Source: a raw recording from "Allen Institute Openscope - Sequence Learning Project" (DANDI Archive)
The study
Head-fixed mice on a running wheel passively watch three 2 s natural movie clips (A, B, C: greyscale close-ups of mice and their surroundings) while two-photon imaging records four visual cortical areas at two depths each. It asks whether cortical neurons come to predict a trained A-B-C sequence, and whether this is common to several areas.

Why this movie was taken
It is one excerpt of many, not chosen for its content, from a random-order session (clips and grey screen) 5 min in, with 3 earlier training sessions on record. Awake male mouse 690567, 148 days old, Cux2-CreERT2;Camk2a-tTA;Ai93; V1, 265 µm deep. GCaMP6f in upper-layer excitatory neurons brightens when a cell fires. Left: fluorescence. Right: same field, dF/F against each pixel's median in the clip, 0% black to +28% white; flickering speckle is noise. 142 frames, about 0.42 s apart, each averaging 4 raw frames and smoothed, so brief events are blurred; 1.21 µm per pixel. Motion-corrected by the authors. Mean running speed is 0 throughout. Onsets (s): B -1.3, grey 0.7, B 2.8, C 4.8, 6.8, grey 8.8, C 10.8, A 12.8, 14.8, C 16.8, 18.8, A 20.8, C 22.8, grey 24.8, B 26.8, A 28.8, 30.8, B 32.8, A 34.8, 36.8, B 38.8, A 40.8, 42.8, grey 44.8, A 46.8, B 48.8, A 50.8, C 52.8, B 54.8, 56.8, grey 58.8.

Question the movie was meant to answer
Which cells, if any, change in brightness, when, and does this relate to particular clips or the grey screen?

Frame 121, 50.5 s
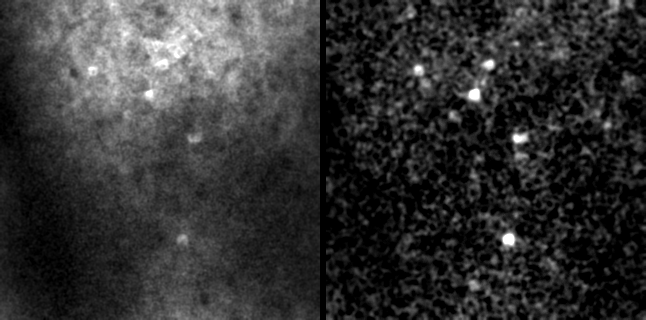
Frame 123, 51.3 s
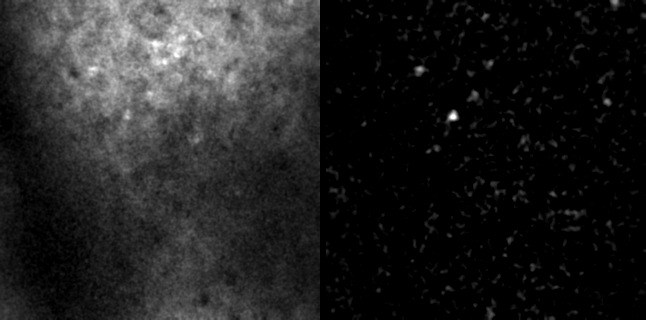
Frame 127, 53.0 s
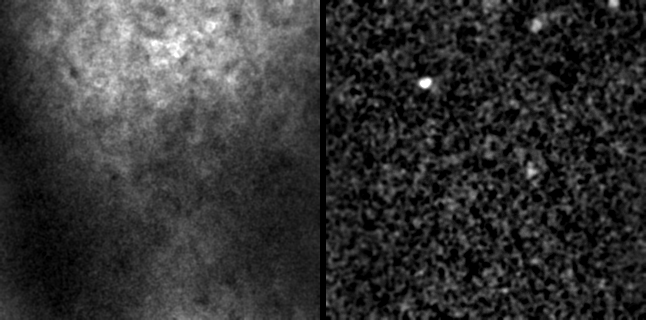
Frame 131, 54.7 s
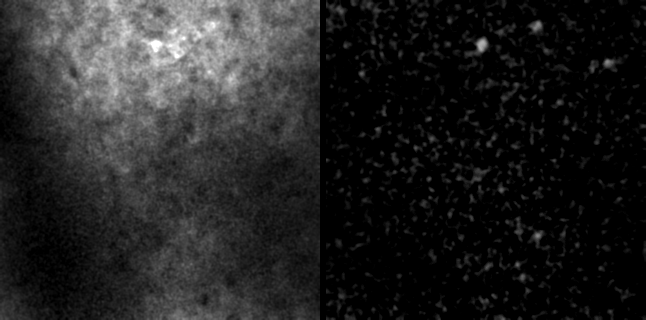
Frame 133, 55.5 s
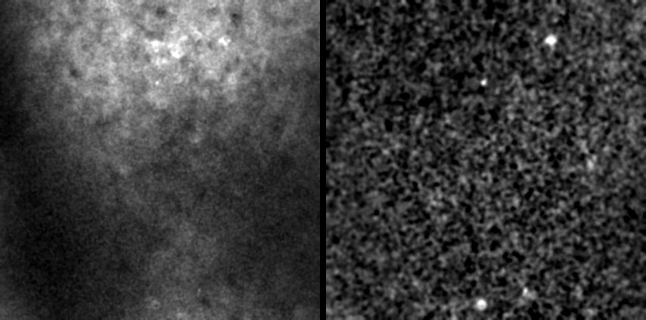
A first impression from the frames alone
The same moment of B recruits overlapping cells late in the movie but not earlier. Seen: six sites active at 50.5 s, 1.7 s into B, are active again at 58.5 s, also 1.7 s into B. The edge and upper-left sites are also active around 56.4 to 56.8 s. The notes found none of the six late in earlier Bs. Established: state and arousal change the gain of V1 responses even without running. Inference: clip content may reach these cells only in a permissive state, or a loosely recurring assembly may fire on its own. The ring-cluster member also fired in grey at 45.4 s, so the group is not purely driven by B.

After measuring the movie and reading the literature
Six V1 spots flash together in two repeats
In a resting mouse, six spots in primary visual cortex lit up together about 1.7 seconds into a short movie clip on two of its last three showings and on none of five earlier ones, but one minute of data cannot tell whether the clip, the animal's state, a gaze shift or a self-driven group of cells was the cause.

Seen: six cell-sized spots in V1 brighten late in two of the last three showings of clip B, two of the six in the other, and none in the five earlier ones. They lie within about two pixels each time, drift is negligible and matching negative spots are nearly absent. Six of ten sites at frame 121 return at frame 140, the best remote match of any busy frame, although a separate detector shares only three. So the first reader's sighting stands.

Untested: why. The decisive tests, sorting every B of the session by pupil, face and gaze, cannot be run, because these data are not available and the excerpt holds eight Bs.

The link to B is not established for these six within the movie. Fourteen of their 37 active frames lie outside B, and shifting them together in time gives as much B activity for 11 of 35 late-window shifts. The whole field is about three times busier late, so part of "late only" is a general rise.

Rec_16015460 shows the same field a week earlier (correlation 0.80). The six do not reappear together in B: one has B events, four have events in C. The wider group active late in the late Bs, 26 ROIs, leans to the same part of B: 9 of 26 respond against 7 of 69 others, p=0.007. This is fragile. Merging close ROIs gives 5 of 20 against 5 of 55, p=0.08; removing one ROI takes the cell shuffle to 0.09; ROIs defined by B 48.8 alone do not pass it; and ROIs defined by late A also lean to B by time shift. In reverse, week-earlier B cells are over-represented across the late Bs (7 of 123 against 12 of 354) but not in B 48.8 itself (1 of 41 against 7 of 118).

The best reading, about 50%, is therefore ordinary: sparse cells, some with a preference for the end of B, varying from trial to trial in a busier epoch. A partly self-driven group (22%) and a gaze shift (15%) stay open. State gating is not shown: similarity between repeats does not rise with population rate in any of six movies and falls in this one. Four-frame averaging limits "together" to 0.42 s, and a one-minute excerpt can make unreliable cells look as if they switched on.

The nearest paper opened, PMC8397750, describes sparse, timed movie episodes of variable amplitude in mouse V1. What is left here is one short further example. Nothing on it was found in the record, and no paper on this dataset was found.

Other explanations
1. Recurring group firing partly on its own, timing in B by chance: about 22%. For: 6 of 10 sites return together; 14 of 37 active frames outside B and 11 of 35 joint shifts as B-locked; a week earlier 4 of 10 sites are coactive in C at 13.9-14.3 s (p=0.045; for the six, 3 of 6, p=0.083). Two random late moments share clip and phase 5% of the time. Against: the weak cross-day B preference.
2. Gaze shift: about 15%. For: early-B and late-B sets share 1 ROI of 12 and 26 (0 of 10 and 20 merged); B-B correlations are 0.13-0.25 among B 26.8-38.8, 0.09-0.44 among the late three, near zero between. Against: B 2.8 does not match the other early Bs; the site at 113-115,160 that fired around the end of three early Bs also fired late in C (6.3 and 12.2 s) and around the end of A 34.8, so it is not specific to B. Eye position unavailable.
3. State gating that lets clip content through (the reader's first idea): about 8%. For: late epoch busier. Against: same-clip similarity does not rise significantly with population rate in any of 6 movies; rho is -0.33 here (p=0.001) and -0.23 in other5 (p=0.011); late A and grey are busier too. State itself not measured.
4. Artefact: about 5%. Image correlation falls slightly late (0.915 to 0.905; 0.895 and 0.892 at the two frames, 8th and 4th percentile), so small jitter or z movement is possible. Averaging 4 raw frames hides order within 0.42 s and smoothing could blend neighbours, so 'together' means within 0.42 s. Projection does not apply (single plane). Per-pixel median dF/F cannot create two matching sets, and the traces come from the left panel. Excerpting is the real risk: 59 s of a session of about 70 min can make unreliable cells look as if they switched on late.

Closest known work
NEAREST: PMC8397750 (Xia et al. 2021, passages opened): V1 L2/3 imaging, awake mice, repeated natural movie. Same: sparse episodes at precise movie times, shared across neurons, amplitude varying across trials and weeks. Differs: one repeated movie, many trials, GCaMP6s. Left as new here: only one more short example; no new principle.
PMC9481246 (passages opened): similarity of V1 responses to movie repeats depends on behavioural state; differs in using spikes, 30 s movies and measured state.
PMC8397766 (passages opened): movie response gain correlates with pupil size (r=0.31), and movie responses drift over weeks.
PMC8376248 (passages opened): spontaneous and evoked ensembles, some lasting weeks; gratings and static screen.
PMC7018721 (passages opened): few cells answer each natural image and patterns vary across trials; static images.
PMC10849505 (opening only): sequence learning in V1; a different question.

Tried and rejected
- Duplicate frames: none; minimum successive difference 5.5 grey levels.
- Ring site being a neighbour in grey: centroids agree within about 1 px.
- The six firing together in B a week earlier: not found; 1 of 6 has B events.
- B locking of the six within this movie: not established; 11 of 35 joint shifts as high.
- Cross-day B preference as a robust population property: weakened. It fails the cell shuffle when one ROI is dropped (p=0.09) and is marginal after merging close ROIs (5 of 20 against 5 of 55, p=0.08). My first draft leaned on it too heavily.
- Cross-day tuning correlation 0.22, n=66 (shift and cell-shuffle p below resolution), is over all ROIs with close ones unmerged; it shows the same cells are followed, not that the six prefer B.
- More activity giving more clip similarity: not found in 6 movies.

